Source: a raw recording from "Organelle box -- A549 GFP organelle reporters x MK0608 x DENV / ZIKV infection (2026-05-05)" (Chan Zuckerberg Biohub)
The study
Live A549 human lung adenocarcinoma cells, each well with one GFP organelle marker and one mCherry virus reporter, are imaged with or without dengue or Zika virus, in the antiviral MK-0608 (an inhibitor of viral genome replication) or its solvent DMSO.

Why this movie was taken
It is one of 16 fields of the uninfected, 30 µM MK-0608 well, a drug-only control to set beside uninfected DMSO and Zika-infected DMSO wells. Top left: GFP-TOMM20, mitochondrial outer membrane (maximum projection, perhaps not the full cell depth). Top right: label-free phase, one plane. Bottom left: mCherry pAL17, a Zika translocation sensor; from general knowledge, such sensors are anchored in the endoplasmic reticulum and enter the nucleus once cut by the viral protease. Bottom right: merge, GFP green, mCherry magenta. Spinning-disk confocal, 0.353 µm per pixel. Four frames at 0, 6, 12 and 18 h after the first; the time of drug addition is not given. Cells can move, divide or detach unseen between frames. Contrast is fixed, gamma 0.7, bright parts may saturate; no bleaching, drift or focus correction. The field was not chosen for its content.

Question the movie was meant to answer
In uninfected cells given MK-0608, do the mitochondria, the sensor's distribution, and cell number and shape change over 18 h, or stay the same?

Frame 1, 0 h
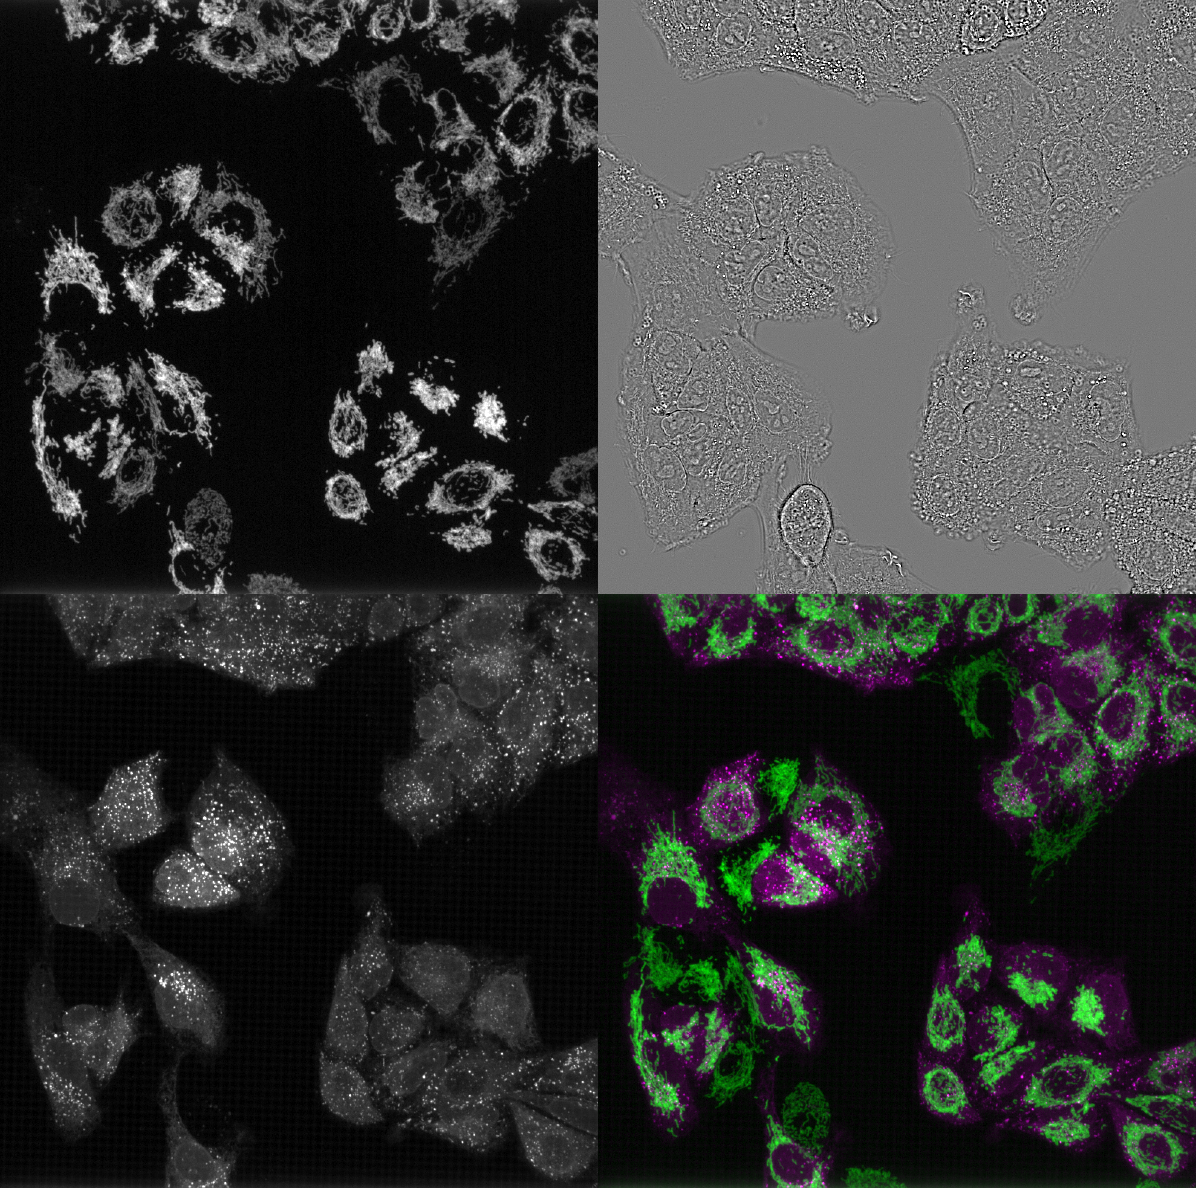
These A549 cells are lung epithelial cells growing as cohesive islands, with open substrate between them to spread into. GFP-TOMM20, part of the import machinery in the mitochondrial outer membrane, outlines a network that normally balances fusion, fission and transport along microtubules. MK-0608 is a nucleoside analogue aimed at the viral RNA polymerase. Some related analogues also inhibit mitochondrial RNA polymerase, so this drug-only well asks whether the host cells and their mitochondria tolerate it.

At this first time point the cells look viable: they are flat, with mostly intact borders, and their mitochondria form perinuclear networks. Some cells extend long tubules outward, while several in the lower-right island hold theirs in compact clusters. With no earlier frame or untreated well here, that variety cannot be credited to the drug. One rounded cell near the bottom of the field has short mitochondria scattered throughout its body and is probably in mitosis.

The sensor varies between cells and is undetectable in some GFP-positive ones. It forms bright puncta, perhaps lysosomal mCherry or aggregates, over a diffuse pool. Many nuclei are as bright as the cytoplasm or slightly brighter; without virus, this suggests a protease-independent baseline, perhaps from incompletely anchored sensor.

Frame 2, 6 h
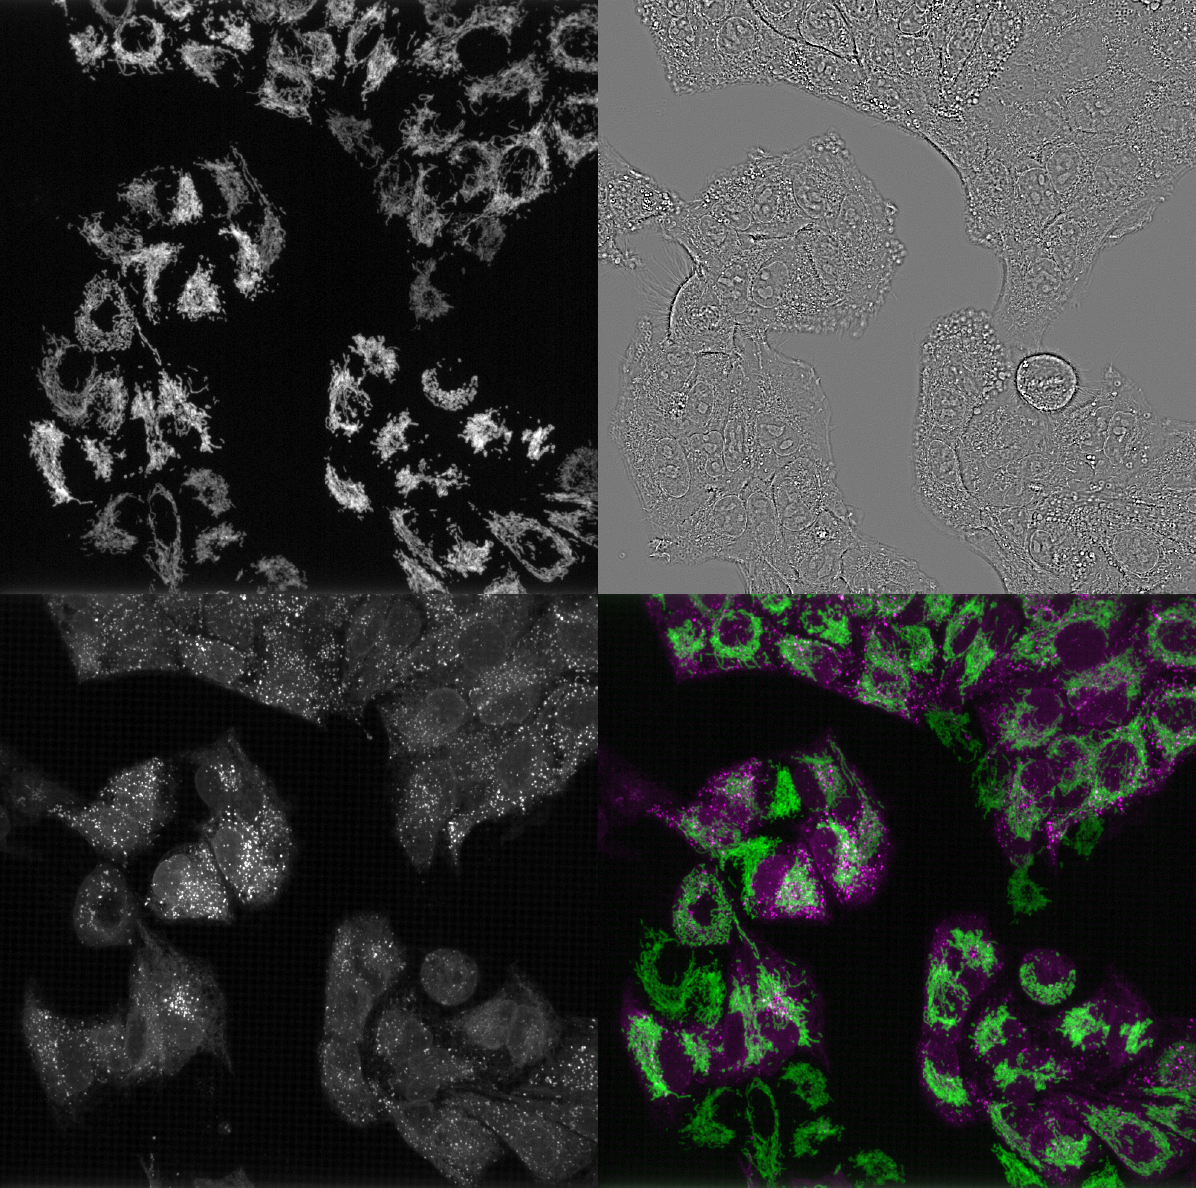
The cells keep migrating and entering mitosis, so the drug has imposed no obvious block on division, although two snapshots cannot give a rate. At the top of the lower-right island, a cell has rounded up with a dark-edged outline and a central band, probably a metaphase plate. Its short mitochondria form a crescent that leaves the middle free, as expected around a spindle. Sensor fills this cell, but with the nuclear envelope probably open, that is not translocation.

A second cell, in the waist of the left-hand cell mass, is probably in early mitosis. It has pulled back from the free edge, leaving retraction fibres, and its mitochondria ring a centre of coarse, thread-like texture without nucleoli, as condensing chromosomes would give. Diffuse sensor in that centre is only about a third of the level around it, whereas nearby flat cells keep sensor in their nuclei. Membrane-anchored sensor kept out by the chromosomes could explain this.

The earlier rounded cell is gone. Two small, dim-TOMM20, sensor-negative cells now lie side by side nearby, plausibly its daughters.

The upper-right island has extended a bridge that now reaches the lower island beside the metaphase-like cell, and a dim network has moved into it. Elsewhere mitochondria remain tubular or clustered without general fragmentation, and sensor puncta and nuclear levels show no consistent shift.

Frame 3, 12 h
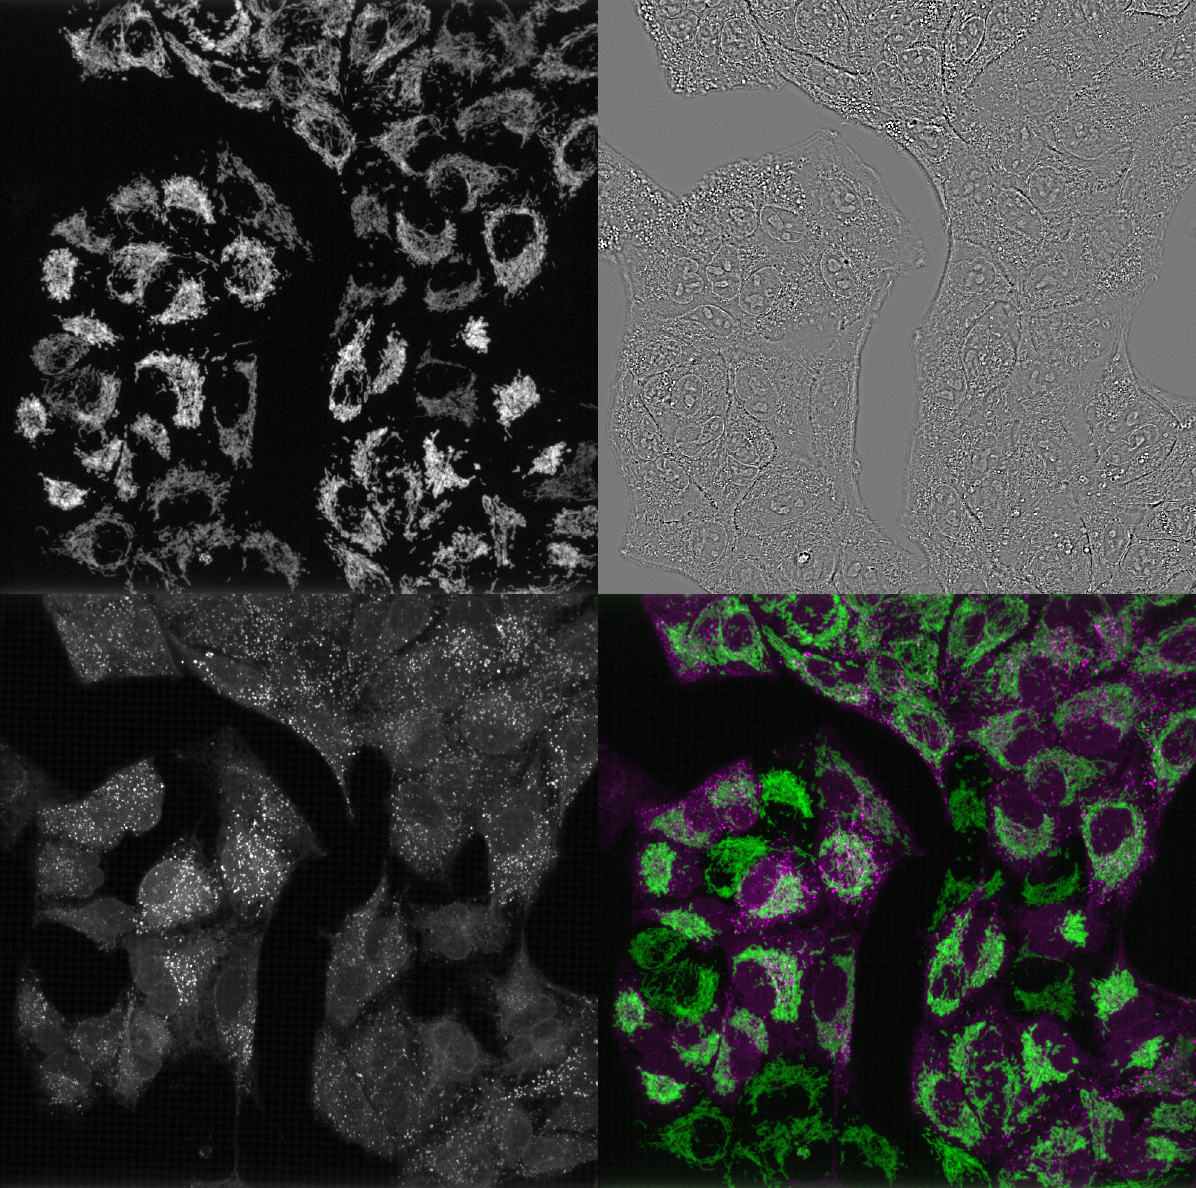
The cells have spread and joined into broader sheets, so motility and adhesion persist in MK-0608; they now cover about 87% of the field, against 75% at 6 h. The two right-hand islands, linked only by a narrow bridge before, are now broadly continuous, with dim-TOMM20, sensor-negative cells filling part of the junction. The left-hand mass, already joined through its waist, has filled the notches on either side of it. The channel between left and right is much narrower, and at its lower end lamellae from the two sides have already met. Most free margins are thin and smooth, probably lamellae with contractile actin along the concave stretches.

The metaphase-like cell is no longer rounded, and flat cells occupy its site, so it probably divided, though its daughters cannot be identified. Where the contracted left-hand cell stood, two neighbouring sensor-positive cells have compact mitochondria. They may be its daughters, as its condensed-looking centre would predict, but migration could also place them there. No cell is clearly rounded now.

Mitochondria remain tubular around nuclei, without general fragmentation or swelling. Sensor puncta persist, and the left-island cell with a bright nucleus looks much as before, supporting a stable baseline rather than progressive translocation.

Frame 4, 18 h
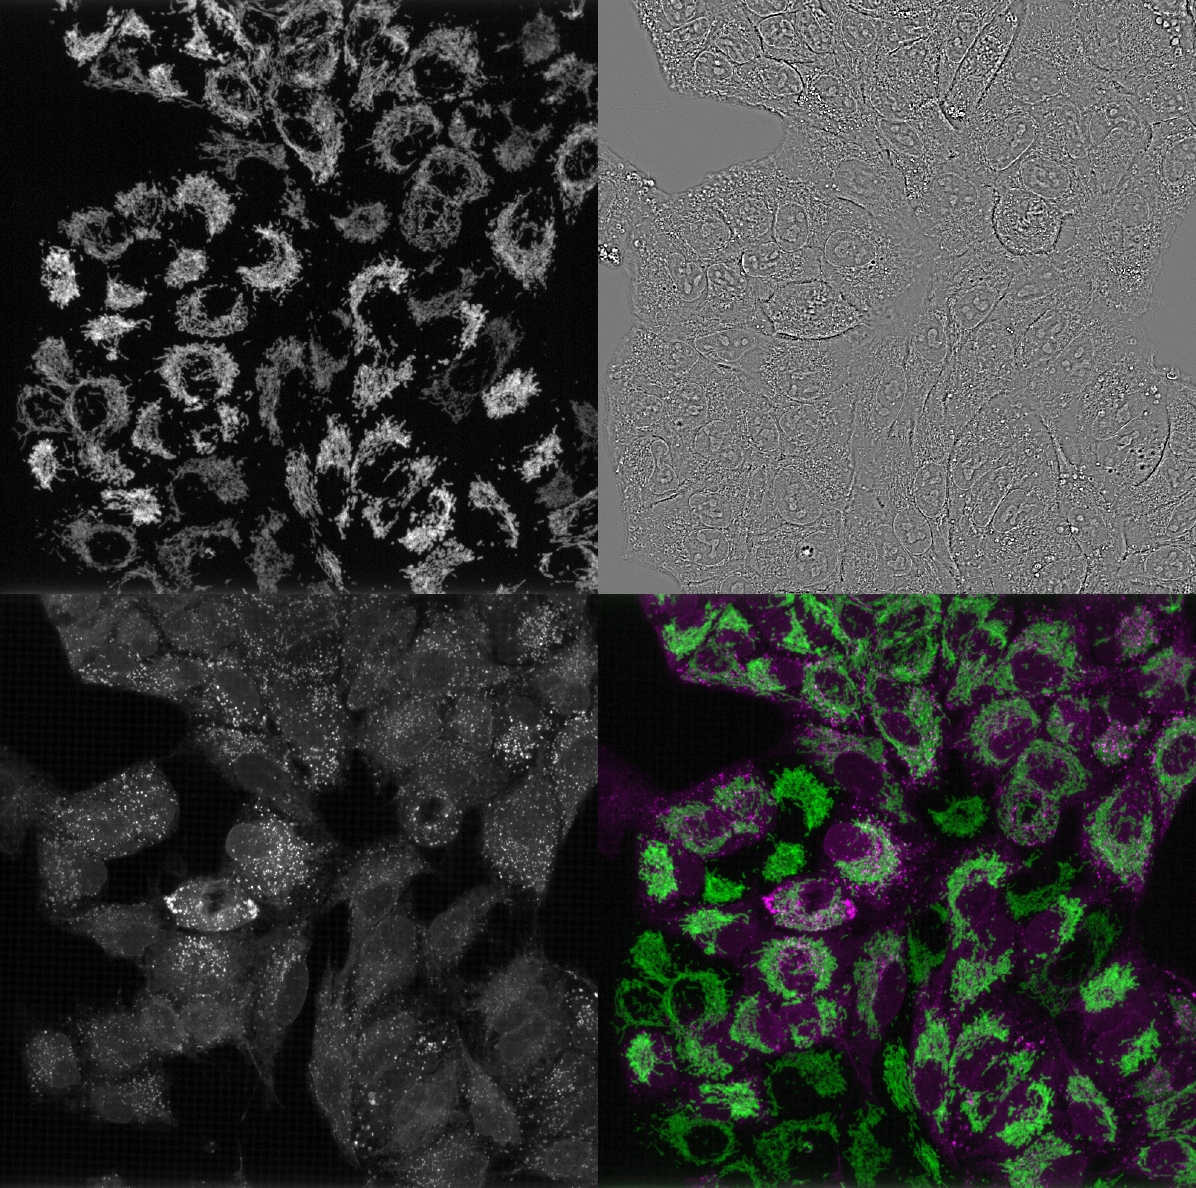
The epithelium has closed nearly all of the channel between left and right, so lamellae from both sides have met and the cells now form a nearly continuous sheet over about 93% of the field, with free substrate left mainly at the upper left and along the right edge. MK-0608 has not stopped them spreading or adhering. Proliferation probably continues too: in the left island, two small sensor-negative cells with compact mitochondria occupy the area where one such cell lay at 12 h, plausibly its daughters.

Two sensor-positive cells have contracted behind dark-edged outlines, one in each former island, and both are probably in early mitosis. Each has a centre of coarse, rod-like texture without nucleoli, probably condensed chromosomes not yet aligned in a plate. Diffuse sensor there falls to about a quarter to a half of the surrounding level, and mitochondria ring or curve around it. The left cell is spindle-shaped, with sensor puncta massed at both ends, and is probably one of the two neighbouring bright-sensor cells seen before. The right one is rounder, with puncta scattered around its centre and fine retraction fibres. Simple retraction would not explain the altered nuclei.

Elsewhere mitochondria remain tubular, while sensor puncta and variable nuclear signal persist. No field-wide toxicity or progressive translocation is visible over 18 h, though subtle drug effects need the DMSO comparison.

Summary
A549 cells grow as an adherent epithelium in which motility, cell contacts and division together close open space. At 0 h they formed three separate masses, with one rounded, probably mitotic cell. By 6 h that cell was gone and two plausible daughters lay nearby. Another cell had rounded up with a probable metaphase plate, a third had contracted in probable early mitosis, and the upper-right island had bridged to the lower one. By 12 h the right-hand islands had broadly merged, the left mass had filled its notches and touched the right at the lower end of the channel, and flat cells occupied the metaphase cell's site. By 18 h left and right had met in a nearly continuous sheet, and two more cells had contracted around probable condensed chromosomes.

The mitochondria stayed mostly tubular, ringing the nucleus, capping one side or packed into clusters, with shorter elements in some rounded or contracted cells. The sensor kept a diffuse pool, bright puncta and variable nuclear signal. Without viral protease, that nuclear signal is probably baseline, perhaps from incompletely anchored reporter; uninfected DMSO fields show it too.

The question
The movie answers this partly. All four frames show tubular mitochondria without general fragmentation or swelling. TOMM20 brightness within them fell by about a tenth, no more than in two uninfected DMSO fields (a sixth to a fifth). Sensor did not shift into nuclei: nuclei at least 2.5 times brighter than their surroundings numbered none or one per frame here and none to two in the DMSO fields, but rose from one to fifteen in a Zika-infected field. Individual cells vary.

Cell arrangement changed clearly. Cells covered about 67, 75, 87 and 93% of the field at 0, 6, 12 and 18 h, a gain close to that of the DMSO fields (72 to 95% and 56 to 78%). Two other drug fields gained less (76 to 93% and 65 to 76%), so one field cannot exclude a modest slowing. The area occupied by TOMM20-labelled mitochondria rose from 18 to 28% of the field, consistent with more labelled cells. Division probably contributed, as the mitotic-looking cells suggest, but migration into the field did too. Most cells stayed flat, without widespread rounding or loss. A few fields, one well per condition and an unknown time of drug addition limit any claim about growth rate, subtle mitochondrial change or exposure.

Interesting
1. Sensor-negative cells often sit together, notably the dim-TOMM20 group at the bottom left from 6 h. This could reflect clonal loss or silencing of the reporter. The grouping is clear, its cause uncertain. Lineage tracking at short intervals, or sorting negative cells and measuring reporter DNA and mRNA, would test it.

2. Some neighbouring cells keep mitochondria in compact clusters while others spread theirs, at every time point. This could reflect cell-cycle stage, crowding or altered microtubule transport. The variation is clear, a drug cause unsupported. Cell-cycle and tubulin markers, with DMSO matched for density, would help.

3. Three contracted cells, one at 6 h and two at 18 h, lose diffuse sensor from a centre that looks like condensed chromosomes, while flat cells keep sensor in their nuclei. A membrane-anchored pool kept out of the chromosome region could explain this, so early mitosis can mimic loss of nuclear sensor. The exclusion is clear, its mechanism a guess. Only the left cell at 18 h also masses puncta at both ends; if they are lysosomal, this might be organelle partitioning, or contraction could have swept them there. DNA, endoplasmic reticulum and lysosome dyes imaged every few minutes would distinguish these.

